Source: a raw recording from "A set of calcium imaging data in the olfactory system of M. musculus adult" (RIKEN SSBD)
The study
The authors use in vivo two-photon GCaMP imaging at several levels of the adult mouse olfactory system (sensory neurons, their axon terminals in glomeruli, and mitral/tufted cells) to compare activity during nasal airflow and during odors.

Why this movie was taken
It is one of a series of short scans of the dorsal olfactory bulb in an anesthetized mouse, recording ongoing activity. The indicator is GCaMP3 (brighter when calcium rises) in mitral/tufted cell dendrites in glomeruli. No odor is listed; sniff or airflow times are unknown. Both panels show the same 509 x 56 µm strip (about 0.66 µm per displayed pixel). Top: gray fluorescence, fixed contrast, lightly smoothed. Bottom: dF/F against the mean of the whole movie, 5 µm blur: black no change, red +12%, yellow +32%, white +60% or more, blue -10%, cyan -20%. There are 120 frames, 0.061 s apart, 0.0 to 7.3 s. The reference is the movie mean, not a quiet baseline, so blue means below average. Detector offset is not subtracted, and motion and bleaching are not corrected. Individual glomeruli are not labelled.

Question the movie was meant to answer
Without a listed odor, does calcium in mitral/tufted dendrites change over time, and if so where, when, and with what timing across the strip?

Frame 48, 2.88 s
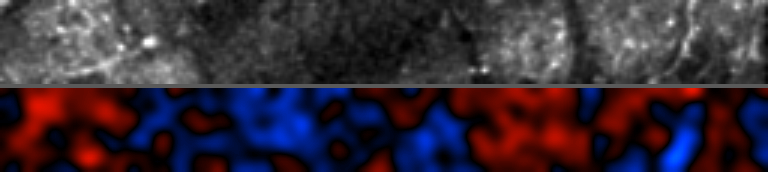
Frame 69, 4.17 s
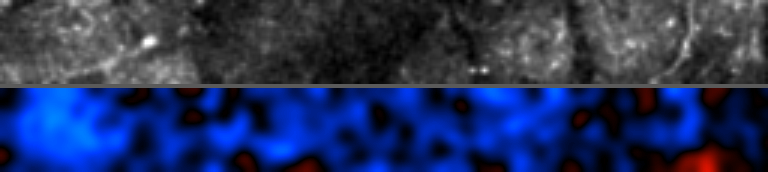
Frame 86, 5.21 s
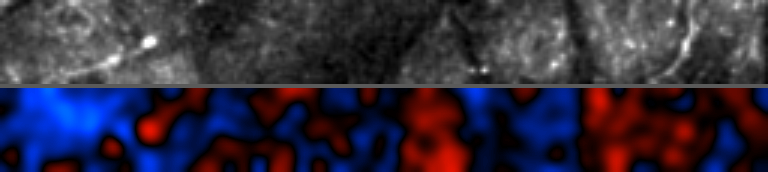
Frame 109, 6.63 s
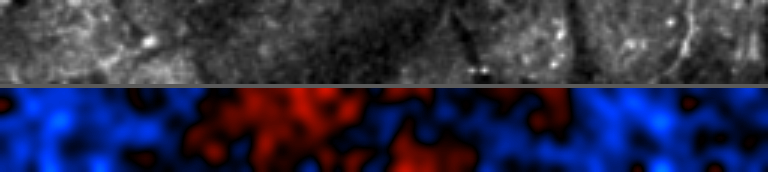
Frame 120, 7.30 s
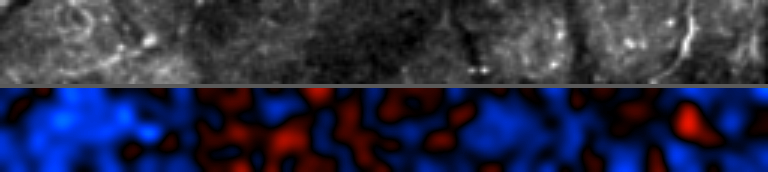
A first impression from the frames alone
Two calcium events in sequence on one process, about 25 µm and 0.8 s apart, with a nearly silent stretch between. The compact swelling rises from about 4.3 s, holds at about 25% through 4.60-4.85 s and fades. As it ends, a second spot nearer the looping tufts brightens by 5.4 s and remains at 5.58 and 5.83 s, while nearby neuropil is mostly at or below average. The grayscale process brightens at the same places without moving. The lag is far too long for a back-propagating spike. Inference: a slow internal-store calcium signal jumping between sites, two separate local entries, slow transmission or glial involvement, or two overlapping cells. A slow saltatory dendritic calcium signal at about 30 µm/s would be notable in bulb principal neurons, but one example cannot establish direction.

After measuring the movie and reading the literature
Slow local calcium flashes off the breathing rhythm
In the mouse smell centre, a thin bright fibre flashed with calcium at one spot and 0.7 seconds later at another about 27 micrometres away; the fibre follows breathing only weakly, nothing shows a signal travelling along it, and a second fibre about 350 to 400 micrometres away flashed at matching times for reasons unknown.

Not tested: which cell this is, what drives the events, and whether the order repeats. There is one ordered pair in one 7 s film, and none in three other films.

The observation itself is right. A swelling beside the left glomerulus ramps up (half-rise 4.41 s), and a thickening about 27 um along the same line jumps up at 5.14 s, each 10 SD above quiet. The lag is 0.7 s and the events overlap. The stretch between is quiet before the second event but brightens afterwards, reaching back towards the swelling. In-plane motion does not explain it.

A signal travelling from one spot to the other is not supported. The second spot was already bright at the start, a third site fired between, and the order across three sites and four events has no fixed direction. A separate continuous process on the right also lights in segments at different times.

I first took these as independent flashes falling in sequence by chance (10-19% for this pair). A further test speaks against that. All three left sites match a particular site on the right process, 350-400 um away (r 0.81, 0.84, 0.67), better than any of 109 time shifts. A fourth right-hand site matches none. The match was found after the fact and rests on a few slow events, so coincidence remains possible, as does a shared driver. A focus shift could mimic it; off-process detail stays equally similar in all windows, which argues against but does not exclude it.

The left process is only weakly tied to breathing. Gain is below 0.6 at 22 of 25 points along it, against 2 of 25 on a parallel line 12 um away. The coupling is mostly above noise, milder in the blurred panel, and not distinctive at the swelling, where neighbouring neuropil is also weak. In other films 3 of 4 and 2 of 2 process sites are low, with one low control of six in each.

The process therefore differs in function from the tuft beside it. It may be a neurite with other input. It may be a pericyte or other glial cell: dark vessel-like stripes run alongside, and cortical capillary pericytes show asynchronous seconds-long signals in soma and processes (PMC8294852). The listed mitral/tufted sensor argues against that. The source paper could not be found. A vessel dye, z-stack and longer recordings would decide.

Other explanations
Travelling or saltatory signal A to B (about 10%). For: order, overlap, peak A-to-B lag correlation 0.92 at 12 frames. Against: stretch between silent before B; B bright at 0 s; B spreads towards A.
Two overlapping cells (about 12%). For: slow A, fast B. Against: continuous thin line and low breathing gain all along it. Needs a z-stack.
Axial focus drift (about 8%). For: it could give matched times at distant sites, and xy registration is blind to it. Against: off-process image similarity does not drop, and an isolated punctum beside the right process varies by only 2% (SD) while R1 rises 85%. Not excluded, because puncta may be vertical dendrites.
In-plane motion or display artefact (under 3%): a check. Remaining 2%: other.
Cell-type rivals, a separate question. Pericyte or mural cell (about 27%): swelling on a process, dark vessel-like stripes, asynchronous signals as in PMC8294852; against: sensor listed as mitral/tufted, B's 0.14 s rise, A and B shorter than the reported 2.4 s mean. OPC or other glia (about 13%): independent domains (PMC10709653); against: sensor listing, reported domains about 5 square um.
Back-propagating spike: excluded as a link from A to B by the 0.7 s lag (established knowledge).

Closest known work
Nearest opened: PMC8294852, cortical mural cells with GCaMP6s. Same: spontaneous, asynchronous, seconds-long calcium in soma and process microdomains of capillary pericytes under anaesthesia. Differs: cortex, pericyte-targeted sensor, labelled vessels. It cites pericyte calcium in the olfactory bulb (Rungta et al. 2018, not opened).
PMC10709653 (opened): OPC microdomains largely independent, mean 1.27 s at rest; cortex, awake, smaller domains.
PMC3610170 (opened): mitral/tufted odor responses sniff-locked under anaesthesia; nothing on local events in single processes in the passages read.
PMC7701096 (abstract only): slow local granule-cell spine signals in slices. PMC6597857 (abstract only): inhalation-linked activity across bulb cell types.
Left as new: such events in a bulb movie listed as mitral/tufted, weakly breathing-coupled, with matched timing on two distant processes in one movie (untested elsewhere).

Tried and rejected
Results against my reading:
(1) Cross-process matching, 3 of 3, against independence; probability lowered from 75% to 40%.
(2) The blurred dF/F panel gives milder decoupling: B 0.59, third site 0.53, stretch between 0.44, punctum 0.76; A is 0.18, but neuropil above A is only 0.28, so A's low gain is not distinctive.
(3) In frames 20-66 A's inner edge is 0.66 and the stretch between 0.74.
(4) A's gray centre is clipped in 79% of frames at one path point, which suppresses gain there.
(5) In movie 30 one process site of four has gain 0.94, and controls as low as 0.45 (movie 30) and 0.05 (movie 07) exist.
(6) The right process cannot support the breathing argument alone: its glomerulus is itself weakly modulated.
(7) Off-process bright spots also change by over 25% (13 of 66 in B's window), but similar counts (1-17) occur in windows across the film.
Rejected: slow/breathing SD ratio, circular for sites chosen for slow events; in-plane motion; fixed direction along either process.
Processing: the dF/F panel's movie-mean reference and 5 um blur can shift baselines and widen spots but not create the sequence, which is in the gray panel. Any frame averaging or depth projection before the file was made is unknown.

